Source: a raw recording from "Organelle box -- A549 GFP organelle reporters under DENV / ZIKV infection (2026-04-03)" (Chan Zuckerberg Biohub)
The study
Live human A549 lung adenocarcinoma cells, each well carrying one GFP-tagged organelle marker (LAMP1, NCLN, PNPLA2, RPL36, GOLGA2 or MAP1LC3B), were imaged in 3D every 6 h on a spinning-disk confocal in two uninfected replicate wells, a dengue-infected well and a Zika-infected well. The collection allows organelles to be compared between these conditions over time.

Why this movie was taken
It is one of 9 fields from the dengue well (C3) with this marker; it was not chosen for what it shows. Left: GFP-tagged PNPLA2, listed as a lipid droplet marker, as a maximum projection that may not span the whole cell depth (gamma 0.7, fixed contrast; the brightest parts can saturate). Right: label-free phase, one plane, reconstructed from brightfield. Only 4 frames, at 0, 6, 12 and 18 h after the first; filming began a few hours after virus was added, dose not given. 0.352 µm per pixel. No channel reports which cells are infected. Cells can move, divide or detach unseen between frames. Bleaching, drift and focus are not corrected. Fields of one well may overlap and are not independent replicates.

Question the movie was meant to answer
In a dengue-infected well, do the PNPLA2-GFP signal, its distribution, or the cells' number and shape change over 18 h, and if so, how?

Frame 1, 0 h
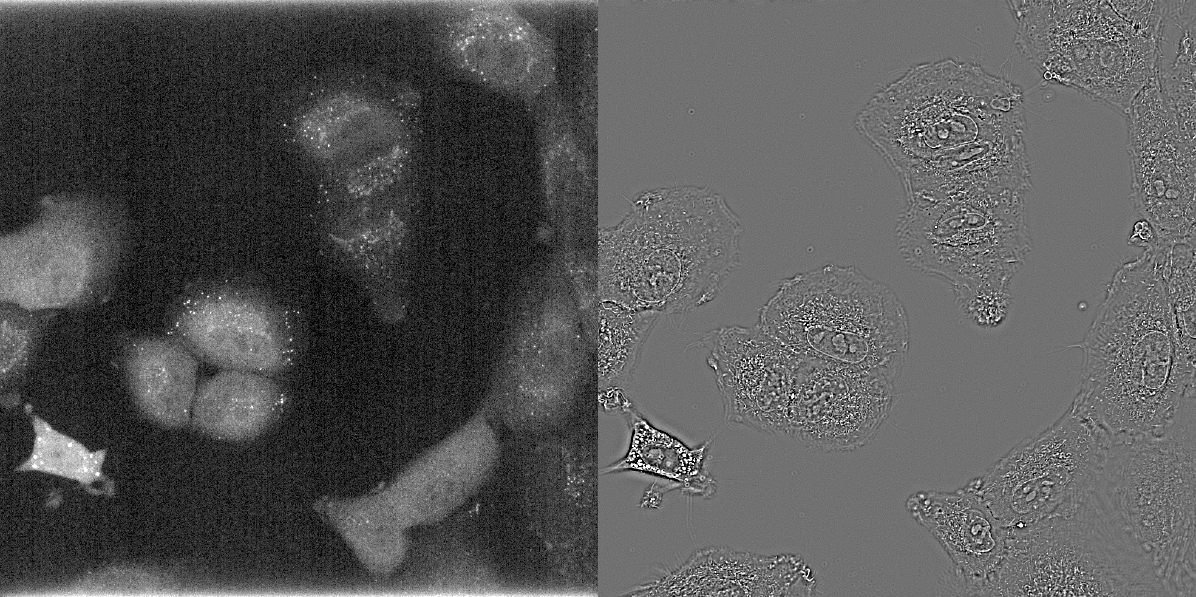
PNPLA2 (adipose triglyceride lipase, ATGL) starts the breakdown of stored fat. It moves between cytosol, ER and lipid droplets, and on droplets it cuts triglyceride to release fatty acids for mitochondria and membrane synthesis. In other studies, dengue virus builds its replication sites on ER membranes and its capsid protein binds lipid droplets. Reports on the droplets themselves disagree: in one study infection raised droplet number about threefold [PMC2760139], while in others virus-induced autophagy consumed droplets to fuel replication [PMC3185800]. The experiment asks whether the lipase's level or location, and the cells' health, shift as infection proceeds.

At this first time point, a few hours after virus was added, most A549 cells look healthy: they are flat and spread in small, subconfluent islands, with clear nuclei and nucleoli in phase. PNPLA2-GFP already differs from cell to cell, as it does in uninfected wells. In the three-cell island it forms a diffuse pool with fine puncta, many near the edges of the upper cell. The group above has less diffuse signal but many puncta around its nuclei, while other cells are almost purely diffuse. The puncta are probably droplet-associated lipase, though no lipid dye confirms this. One small, contracted, granular cell is brightest, with larger spots; its compactness and thickness could concentrate the signal. It looks stressed, but infection this early is only one possible cause.

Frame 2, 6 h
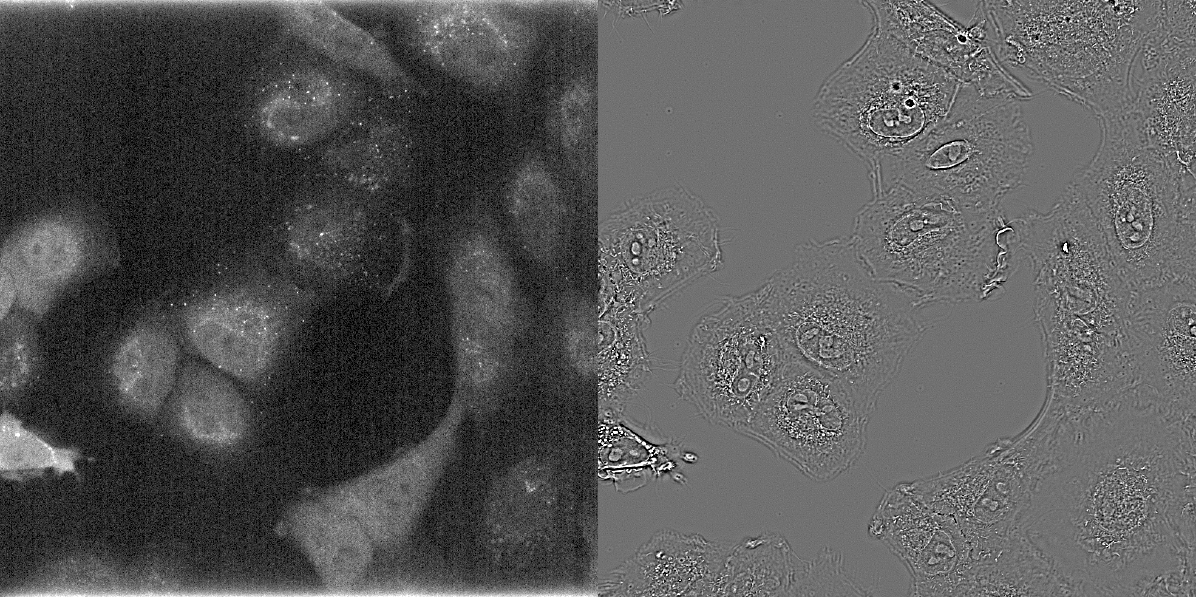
The cells are mainly migrating and respreading. In the three-cell island, cells have flattened into broader lamellae, and the upper one now reaches the group above it. Its PNPLA2 puncta, earlier lined up along its sides, now lie mostly around the nucleus, with a few still outlying. Droplets may have moved inward on microtubules, or peripheral ones may have been consumed while others formed; six hours between frames cannot separate these. Bright puncta are somewhat fewer across the field, down by about a third, but uninfected wells lose some over the same interval, so this does not point to dengue.

In the group above, the lower cell has lost its tapered tail and raised a ruffled edge, where a thin arc of PNPLA2-GFP probably marks cytosol in the folded membrane. All three punctate members of this group remain, and a narrower, more diffuse cell now lies beside them at the field edge, so it probably moved in from outside. The diffuse pair near the bottom stays diffuse and about as bright while one cell stretches toward its neighbours, so cell-to-cell differences persist. The contracted cell has shifted partly out of view; the part still visible is bright, narrow and granular, with a nucleus and nucleoli, so it has not visibly died or recovered.

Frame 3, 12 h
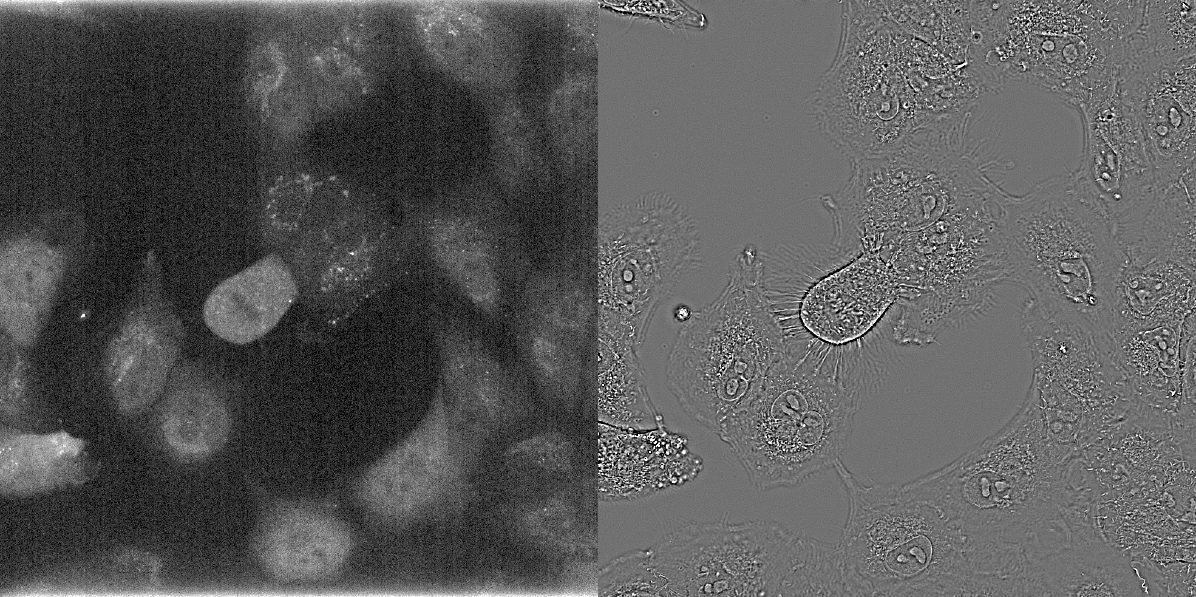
The upper cell of the three-cell island has probably rounded up for mitosis. It has contracted into a smooth, compact body, with fine retraction fibres radiating over the ground its lamella covered. No nucleus or nucleoli are visible in phase, and PNPLA2-GFP fills the cell except for a dim central band, where condensed chromosomes may exclude it. The smooth, unblebbed outline argues against apoptosis, though the outcome is not yet visible. Its brighter signal probably reflects thickness and rounding rather than more lipase.

Most of its puncta are gone from view, but mitosis need not be the reason: the brightest puncta have also thinned in other cells, to fewer than half of those seen six hours earlier across the field. Lipase may be leaving droplets, droplets may be shrinking, or slightly softer focus may dim such small spots. Uninfected wells vary over this interval, from no loss of bright puncta to a modest one, and no channel marks infected cells, so the change cannot be credited to dengue.

The left neighbour has drawn out a tapered process, and the lower neighbour shows two nuclear outlines, as in a binucleate or lobed nucleus. The diffuse bottom pair has moved apart with its signal undimmed. The group above has separated into an upper and a lower cluster, both still punctate near their nuclei. The cell at the edge where the contracted one stood is still bright and densely granular but much broader; if it is the same cell, it has partly respread. Widespread cell loss is not evident.

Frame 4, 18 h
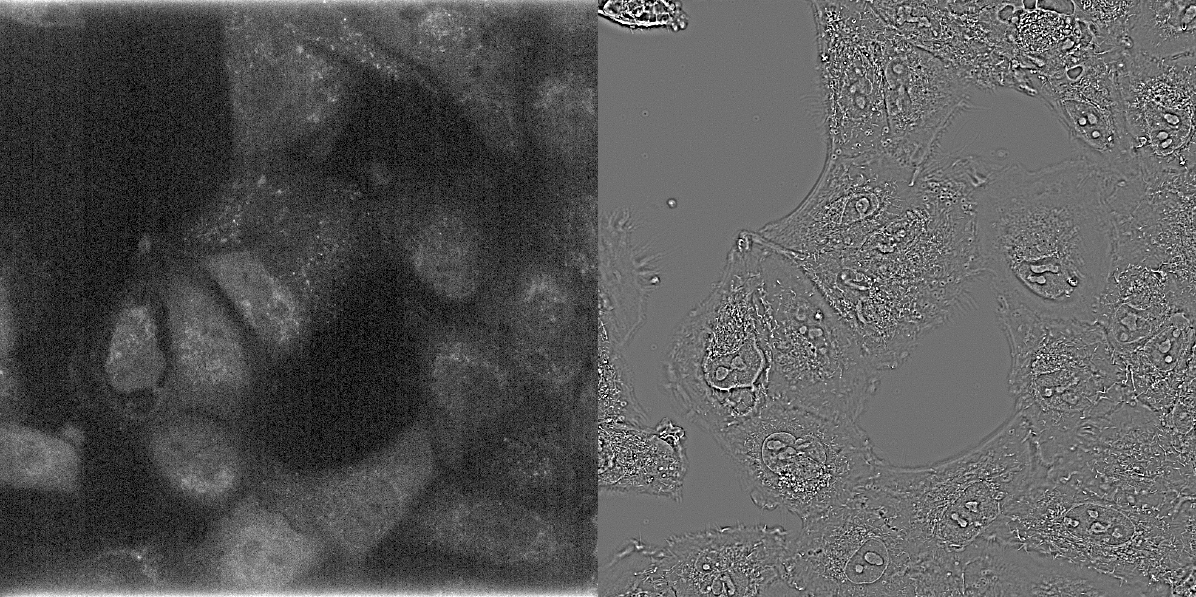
The rounded cell has probably completed mitosis, supporting the earlier reading over apoptosis. Two spread cells with nuclei and similar diffuse PNPLA2-GFP, within about a tenth of each other, now flank its former site, separated by a straight border, as expected if cytosolic lipase was shared between daughters, though the division itself fell between frames. Both hold soft patches but few bright puncta, so lipase has at most begun to gather on droplets again.

The left neighbour's signal has become a compact, sharp-edged, nucleated territory with a dark cleft along one side and a dim apron around it. Phase shows a bold curved line around its nucleus and, just outside that line, a second rounded profile that could be another nucleus. One cell enclosed by or lying on another would fit, as would a fold, a large vacuole or local retraction. The edge cell thought to be the contracted one has lost its bright spots and dimmed, but it is now broad and fine-textured with a thin margin, which suggests further respreading; a folded knot remains at its corner. Near the top edge, another cell now looks coarsely vesiculated.

Most cells remain spread, and the upper group is still punctate though its puncta are fainter than at the start. Across the field, bright puncta stay about as scarce as six hours earlier, near 30% of the starting number. Uninfected fields also end below their start, at about a third to two thirds, so the decline is shared by many cells but cannot be assigned to dengue.

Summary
PNPLA2 (ATGL) starts breaking down stored triglyceride, moving between a cytosolic/ER pool and lipid droplets. Other work reports both more droplets [PMC2760139] and droplet consumption [PMC3185800] in dengue-infected cells. Here A549 cells differed from 0 h: some held mostly diffuse lipase, while the upper group had many puncta, probably droplets, around its nuclei. By 6 h cells had respread, and the upper cell of the three-cell island had puncta mainly around its nucleus rather than along its edges. At 12 h this cell had rounded on retraction fibres, with diffuse signal, few visible puncta and a dim central band, while bright puncta had thinned across the whole field. At 18 h two spread cells flanked its site, so it probably divided between frames. Its left neighbour then showed a sharp-edged, nucleated PNPLA2 territory beside a dark cleft. The contracted, granular cell was brightest at 0 h; if the cell later seen at that edge is the same one, it respread and dimmed. Most other cells stayed spread and filled more of the field.

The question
The movie answers this partly. Bright PNPLA2 puncta became scarcer in many cells: leaving out the contracted cell, about 118, 80, 31 and 34 were counted at 0, 6, 12 and 18 h. Two other dengue fields ended at about 20% and 67% of their starting counts, and three uninfected fields at about 32 to 65%, so the ranges overlap and no dengue effect can be claimed. Lipase release, droplet consumption or slightly softer focus could each contribute. Bleaching alone is unlikely, because one cell of the diffuse bottom pair kept its brightness to 18 h and average signal held up in other fields. Diffuse signal fell mainly in the contracted cell and the three-cell island, where spreading would thin it. Cells covered more of the field (about 58% to 78%) through spreading, arrival and probable division, with no evident widespread loss; uninfected fields filled too. Mixed punctate and diffuse cells, and occasional contracted ones, also occur without virus. No channel marks infected cells, so no single-cell change can be assigned to dengue.

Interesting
1. Punctate and diffuse cells coexist throughout, in uninfected wells as well. Cells may differ in droplet load, or in tagged-lipase level or recruitment. The difference is clear; its cause is unknown. A droplet dye, with PNPLA2 and its coactivator ABHD5 measured per cell, would test this.

2. Bright puncta were scarce in the rounded cell at 12 h and still few in its probable daughters at 18 h. Because puncta thinned in non-dividing cells too, a release of lipase at mitosis is not needed to explain this. Falling droplet stores as cultures grow is one guess. Full-depth stacks every few minutes with DNA and droplet dyes, in infected and uninfected wells, would separate these.

3. At 18 h the left neighbour's compact territory, dim apron and second nucleus-like profile could mean one cell enclosed by another, a large vacuole or a fold. Confidence in any one is low. Separately, a cell near the top edge is coarsely vesiculated; another field of this well has clearly vacuolated cells at 18 h, and three uninfected fields show none as marked. That is too few to link to dengue. Membrane and lysosome dyes in 3D, with viral antigen staining, would test both.

